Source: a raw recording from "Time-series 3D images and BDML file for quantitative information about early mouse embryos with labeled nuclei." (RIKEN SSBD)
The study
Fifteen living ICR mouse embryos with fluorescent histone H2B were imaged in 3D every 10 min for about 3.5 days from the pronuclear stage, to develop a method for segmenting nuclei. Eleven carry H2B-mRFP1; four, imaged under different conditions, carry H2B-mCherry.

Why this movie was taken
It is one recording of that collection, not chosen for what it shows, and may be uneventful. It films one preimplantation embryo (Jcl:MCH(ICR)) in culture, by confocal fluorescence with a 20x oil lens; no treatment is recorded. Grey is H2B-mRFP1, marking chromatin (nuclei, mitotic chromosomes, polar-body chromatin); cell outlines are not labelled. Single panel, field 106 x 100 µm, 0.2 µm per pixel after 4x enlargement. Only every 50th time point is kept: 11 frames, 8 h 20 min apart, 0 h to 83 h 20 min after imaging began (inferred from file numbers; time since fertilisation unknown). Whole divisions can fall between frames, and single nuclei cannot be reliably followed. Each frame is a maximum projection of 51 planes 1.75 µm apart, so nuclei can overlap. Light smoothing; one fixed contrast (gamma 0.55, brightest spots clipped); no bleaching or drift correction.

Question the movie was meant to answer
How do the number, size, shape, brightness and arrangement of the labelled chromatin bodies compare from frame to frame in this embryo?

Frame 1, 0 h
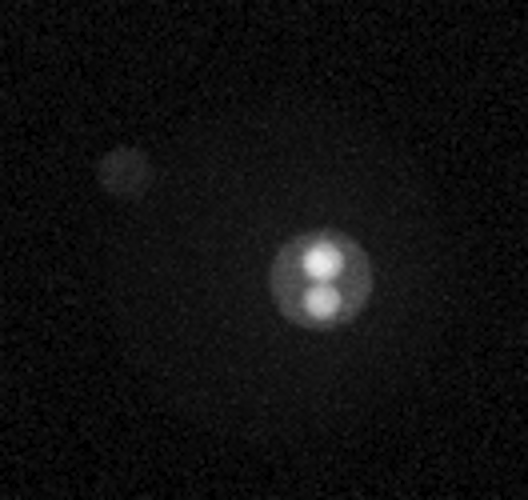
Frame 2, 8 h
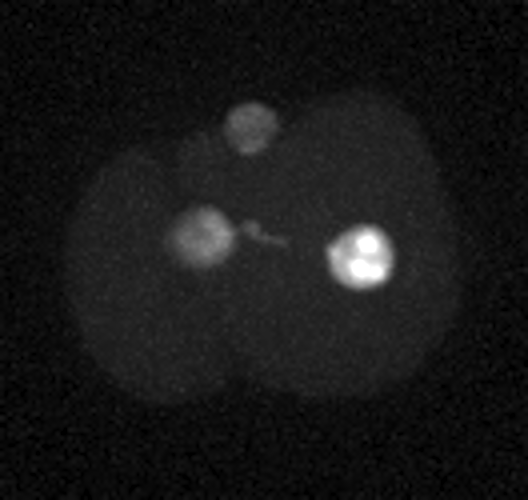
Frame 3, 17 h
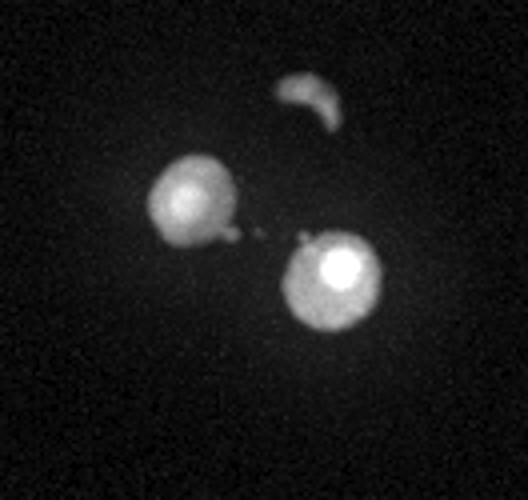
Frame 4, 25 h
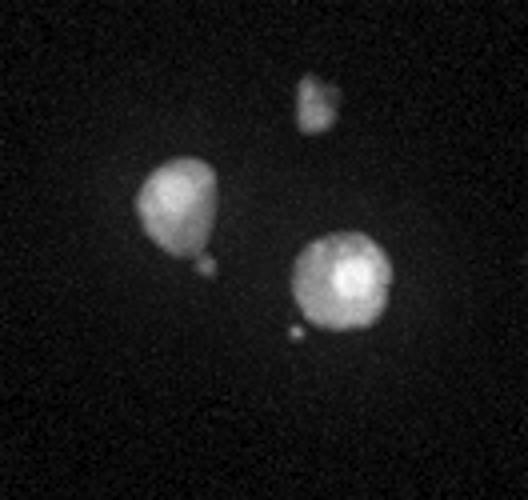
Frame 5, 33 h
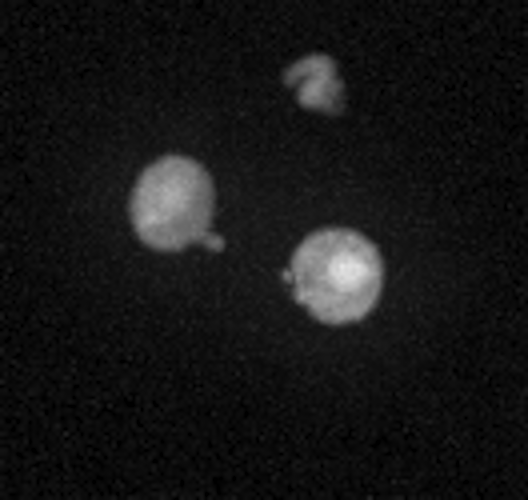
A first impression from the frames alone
First mitosis leaves a chromatin strand that appears to resolve into a body at each sister nucleus. Seen: at 8 h a thin H2B-positive strand with a bead runs from near the dimmer nucleus toward its sister, whose near edge is pointed. At 17 h the strand is gone, and a small body sits at the facing edge of each nucleus with a faint speck between them. Bodies persist at both nuclei to 33 h. Inference: a chromatin bridge or lagging chromosome broke and both ends were kept as a bud or micronucleus. The notes report no such strand in three siblings, and this embryo later stalls and carries many small bodies, so one early error may have shaped its whole development. Anaphase itself was not captured.

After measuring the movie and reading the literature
Chromatin strand after a mouse embryo's first division
In one of four cultured mouse embryos examined, a thin thread of chromatin lay between the two nuclei soon after the first division and small chromatin bodies were later seen beside both; this fits a known kind of chromosome separation error, but the frames are too far apart to show that the thread became the bodies.

The tests that would settle this claim, 3D stacks every 10 min through anaphase and identification of the DNA, could not be run here. What follows concerns one embryo of four.

At 8 h a bead with a tail, about 9 um long, lies between the daughter nuclei at a mean level of 66, against 35 +/- 4 for random paths. Raised H2B in the cytoplasm and small nuclei suggest a recent division. The strand adjoins the dimmer nucleus and points towards a blunt corner on its sister, but stops short: the gap reads 42.4 against 38.1-42.3 in parallel strips. A continuous bridge is not shown.

At 17 h each nucleus has a small body near its facing edge, 11 and 27 degrees off axis, with a speck between. The left body looks like one bud persisting to 33 h. The right is not continuous: at 25 h it is a brighter detached spot 72 degrees off axis, and at 33 h a small one is again near the facing side. Nuclear rotation or two different bodies would each explain this. The first reader's account therefore holds for 8 and 17 h and needs correction afterwards.

No sibling shows a strand (0 of 3), or such bodies in 18 nucleus views at 8-25 h; planted bodies were recovered in 107-108 of 108 trials per setting. Two cautions go against a clean contrast. The siblings are further past division at 8 h, so lack of a strand says little. And embryo 04 has a faint round blob between its nuclei, probably its polar body, showing that projection can place unrelated material there.

The best explanation is lagging or bridging chromatin from the first mitosis, with micronuclei or buds following. That the strand is such chromatin is likely; that it supplied a body is plausible; that one bridge broke and was shared is a minority reading, since separate lagging fragments would look alike at this interval. Only one pronuclear outline is visible at 0 h, so an earlier fault, or overlap in depth, is also possible. Any role in the later failure is untested.

The probable source paper, identified by inference, reports that its embryo 10 failed at 9-15 cells and was abnormal early, without naming a segregation error in the passages read; its long 3-cell stage does not obviously match these frames. The nearest known result, PMC6972754, found first-mitosis micronuclei in 9 of 245 embryos imaged in the same way, few reaching blastocyst, and aneuploidy in all seven sequenced. This is a likely new case of that known kind.

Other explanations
1. Independent lagging chromosomes or acentric fragments, no bridge. FOR: bead, incomplete strand, speck at 17 h; lagging chromosomes with micronuclei are the published mouse category. AGAINST: drawn-out tail, sister's corner. About 40%; a sub-case of the best explanation that these data cannot separate from a bridge.
2. Polar-body debris or another object at a different depth projected between the nuclei. FOR: maximum projection only; embryo 04 shows a probable polar body doing this; the polar-body-like mass here is unusually bright (0.24 against 0.04 in two siblings at 17 h). AGAINST: that mass is separate at 8 h, about 21 um away, and the object is a thin tail aligned with both nuclei. About 15%.
3. The 17-33 h bodies are interphase buds or blebs unrelated to the strand. FOR: the left body looks attached and its area rises from 6 to 15 um2; the right is not continuous. AGAINST: 0 of 18 sibling nucleus views show one. About 25%.
4. An earlier fault (abnormal pronuclei, damaged DNA, late zygote) caused strand, bodies and failure alike. FOR: one round pronuclear outline at 0 h (20.9 x 20.5 um) where each of 3 siblings shows two, though overlap in depth could hide a second; division seems late. About 50%; rivals only the causal claim.
5. Noise or display scaling: rejected.

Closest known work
NEAREST, opened: PMC6972754. Live H2B-mCherry imaging of ICR IVF embryos. Micronucleus-forming errors at the first mitosis in 9 of 245 embryos (3.7%), 2 of which reached blastocyst; all 7 sequenced embryos of this class were aneuploid, 6 in both blastomeres; a micronucleus touching a nucleus is described. Same: first mitosis, micronuclei, poor development. Left as new: only a possible strand with bodies at both sisters, which the passages read do not describe, in one embryo and with the link untested.
PMC8998204 (opened, passages): induced zygotic DNA damage; fragments in only one blastomere.
PMC8722392 (opened, passages): Smc3-deficient zygotes with lagging chromosomes, micronuclei, 2-cell arrest; mutant.
PMC9643329 (opened, passages): first human mitosis, lagging chromosomes to micronuclei; cites about 2% for mouse.
PMC5945782 (opened, passages): bovine; abnormal segregation linked with delayed first cleavage.
PMC10875028 (opened, one passage): review; micronuclei may move by a chromatin bridge.
PMC7347108 (not opened; abstract): bridge breakage after one division error.

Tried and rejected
Noise: rejected. Saturation or scaling: rejected. Complete nucleus-to-nucleus bridge at 8 h: not found. Bodies staying at both facing edges to 33 h: fails for the right body at 25 h. Missed bodies in siblings: unlikely, 107-108 of 108 synthetic bodies found per setting; the synthetic bodies are idealised round spots, tested on cropped images. Siblings as stage-matched negatives for the strand: rejected. Threshold 40 in the main 8 h frame is unusable, since bright cytoplasm is itself detected. Sister brightness asymmetry (530 against 1,993 at 8 h) as unequal DNA: not used, depth and focus affect it. A first attempt at the injection test returned no output. Searches for a mouse zygote bridge precedent found none closer than PMC6972754, within open titles and abstracts only.

